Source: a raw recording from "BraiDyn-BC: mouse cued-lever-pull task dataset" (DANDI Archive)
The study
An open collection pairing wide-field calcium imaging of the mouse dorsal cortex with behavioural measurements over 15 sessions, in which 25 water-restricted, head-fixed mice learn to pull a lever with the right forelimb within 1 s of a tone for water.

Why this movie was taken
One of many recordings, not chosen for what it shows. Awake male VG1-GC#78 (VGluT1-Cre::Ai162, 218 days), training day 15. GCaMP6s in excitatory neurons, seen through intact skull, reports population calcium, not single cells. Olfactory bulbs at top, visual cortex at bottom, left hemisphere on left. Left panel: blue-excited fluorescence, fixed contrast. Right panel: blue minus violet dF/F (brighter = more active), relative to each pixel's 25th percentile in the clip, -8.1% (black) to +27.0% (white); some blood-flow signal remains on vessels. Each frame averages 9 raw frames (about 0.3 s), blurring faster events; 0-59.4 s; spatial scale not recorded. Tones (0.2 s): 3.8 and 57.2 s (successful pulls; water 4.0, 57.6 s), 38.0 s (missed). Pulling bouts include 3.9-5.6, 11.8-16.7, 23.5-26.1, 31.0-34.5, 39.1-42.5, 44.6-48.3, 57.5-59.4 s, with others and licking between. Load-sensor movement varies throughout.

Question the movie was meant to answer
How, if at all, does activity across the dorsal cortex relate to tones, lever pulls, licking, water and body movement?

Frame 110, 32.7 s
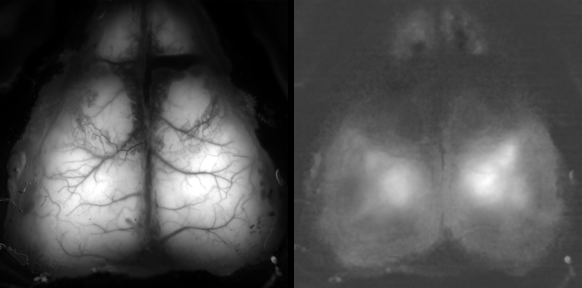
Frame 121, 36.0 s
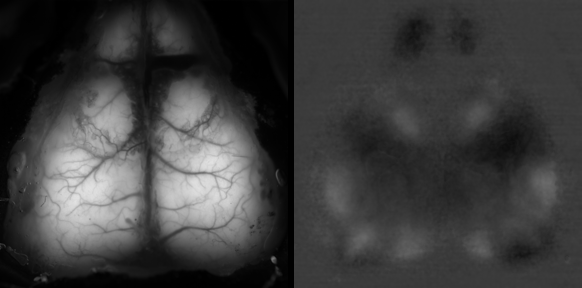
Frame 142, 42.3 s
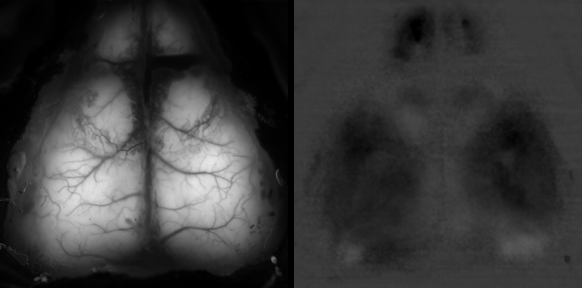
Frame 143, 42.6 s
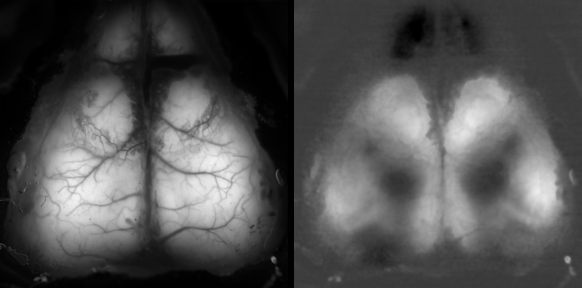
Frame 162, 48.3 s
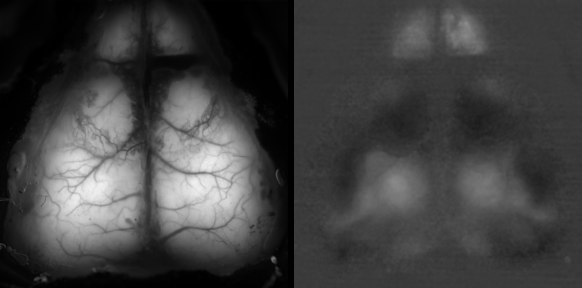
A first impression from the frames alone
One flare recruits the retrosplenial midline and outlines sharp limb 'holes', unlike the other flares. At 42.6 s both midline strips, frontal motor and barrel cortex are bright together, one 0.3 s step after the cortex was at or below reference. Rounded limb territories stay dark. At 21.9 and 23.7 s frontal and barrel cortex are also bright, but the midline is not and visual cortex is far below reference, whereas at 42.6 s visual cortex is nearer reference. The flares may therefore be at least two network events, one including retrosplenial (default-like) cortex. The dark limb islands show selective exclusion, though active inhibition is only a guess.

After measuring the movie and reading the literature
Midline cortex joins some flares, by varying amounts
In an awake mouse, one sudden burst of brain-surface activity clearly included the midline (probable retrosplenial) area while the hindlimb area barely joined; across 46 similar bursts in three mice the midline share varied widely, with no sign found of a separate class of burst.

The tests that would settle the two-class claim were not run: the order of areas at 30 Hz, clustering of registered maps, and comparison with pupil and whisking. What follows is limited to one-minute clips at 0.3 s per frame.

At 42.6 s the cortex goes from quiet to strongly active within one frame. Frontal and barrel cortex rise 18-21%, two strips beside the midline, in the position of retrosplenial cortex, rise 14%, hindlimb cortex 4% and visual cortex 2%. The strips peak either side of the sinus, the jump is in uncorrected blue fluorescence, and the picture moves 0.04 pixel. A neural event is by far the likeliest source. Averaging nine raw frames could hide a travelling order, so 'together' means within 0.3 s.

Two parts of the first description change. At 23.7 s the midline also steps up, by 8%, but from a low level and so looks dim; at 21.9 s it hardly moves. The limb 'holes' did not fall: their weakest points rose 2.5-3.5%, with gradual edges. They are left out, and inhibition is untested.

Do flares fall into two kinds? Among 46 flares in three mice, the midline share ran from negative to above one, 24 were at least 0.4, and one Gaussian fitted better than two. That test is weak and has no positive control. Against a simple continuum, the 42.6 s combination of high midline and low limb share is rare: 1 of 46 by a strict rule, 4 of 46 by a relaxed one, all in this mouse. In 17 of the 24 high-midline flares limb cortex joined too, so many are broader rises. Similar-looking frames occur in other mice, but fail the relaxed numerical rule. 

A lead arose afterwards. In mouse #78, high-midline flares fell within half a second of a pull onset in 10 of 12 cases, others in 4 of 17. Against it, only 1 of 3 in the main movie and 1 of 6 in mouse #87 did so, and the continuous correlation is not significant. The 42.6 s flare itself follows the end of a pull. The midline share also depends on activity before the flare. No cause is established, and 'default-like' is unsupported: barrel cortex is strongly recruited.

The source passages read do not describe this. The nearest paper opened, PMC12871110, reports recurring retrosplenial motifs, one preceding movement; barrel-motor co-activation is also published (PMC5328594). What remains is one clear joint event and a graded midline share in a small sample: a new example of known cortex-wide motifs.

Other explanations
(a) Discrete retrosplenial class: about 20%. For: 143 is extreme in its midline/limb combination; 21.9 s has midline +1.4 with M2 and barrel +16. Against: intermediate shares fill the gap.
(b) Whole-cortex movement or arousal rise: explains many high-midline flares. Hindlimb share is also >=0.4 in 17 of 24 of them, and the two shares correlate in #78 (rho 0.51, p 0.005). Midline rises at pull onset in 4 of 5 movies tested (none of 1000 shifts as large; #129 p 0.38). It does not explain 143, where limb share is 0.20.
(c) Sinus or blood flow: under 3% for 143. Midline vessel signal is visible in #105 and #129, so those count less.
(d) Motion: under 2% for 143. One #87 flare (frame 50) has image defects at the midline (a check maps).
(e) Starting level: low pre-flare hindlimb (rho -0.43, p 0.02) and visual level (-0.41, p 0.03) go with higher midline share, so part of the spread may be state before the flare.
(f) Pull end or lick preparation as trigger of 143: untested, one event.
(g) Active limb inhibition: not supported; limb rose, and only excitatory calcium is recorded.

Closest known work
Nearest opened: PMC12871110 (keyword passages), wide-field motifs in Shank3 mice: 17 basis motifs, including localized retrosplenial bursts and a parietal-retrosplenial motif more active 1 s before movement. Same: brief retrosplenial events recurring across mice. Differs: the passages describe no joint frontal-barrel-midline event sparing limb cortex. Left as new: only that joint map and its graded midline share.
PMC5328594 (passages): single barrel neurons map to barrel plus motor cortex bilaterally. Same: the frontal-barrel pair. Differs: spike-triggered averages.
PMC11116703 (passages): retrosplenial independent components strongest in deep anaesthesia, weakest awake. Differs: state, method.
PMC9876570 (passages): voltage falls most in agranular retrosplenial cortex around awake ripples; hippocampus not recorded here.
Abstract only: PMC7096182 (retrosplenial modulation around ripples), PMC10120783 (M2 connectivity at starting and stopping). Not openable: PMC6608481, PMC9201596.

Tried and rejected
Rejected for 143: sinus/violet artefact, motion, repeated or saturated frames, limb suppression, response to the tone (nearest, 38.0 s, is 4.6 s earlier).
Not run: raw 30 Hz order, pupil, whisking, atlas registration, multi-area clustering, power check of the BIC test, violet channel alone.
Against the pull-onset lead: continuous test weak (rho -0.32, p 0.09); Fisher p 0.0025 treats flares as independent and follows a post hoc cut. ROIs placed by hand; #78 movies aligned by a fixed shift.
Processing limits: each frame averages 9 raw frames, so a travelling wave within 0.3 s plus slow GCaMP6s could look like a joint rise. Per-pixel 25th-percentile baseline makes absolute 'dark' and 'bright' depend on clip history; steps avoid this. The display floor clips visual cortex at -8.1% at frames 78-79, so its step at 23.7 s is underestimated. Clips are 1 min excerpts of 10 or 30 min. Scatter may account for some of the small limb rise. None of these would create paired midline strips.
My first draft said four mice had detected flares; it is three.

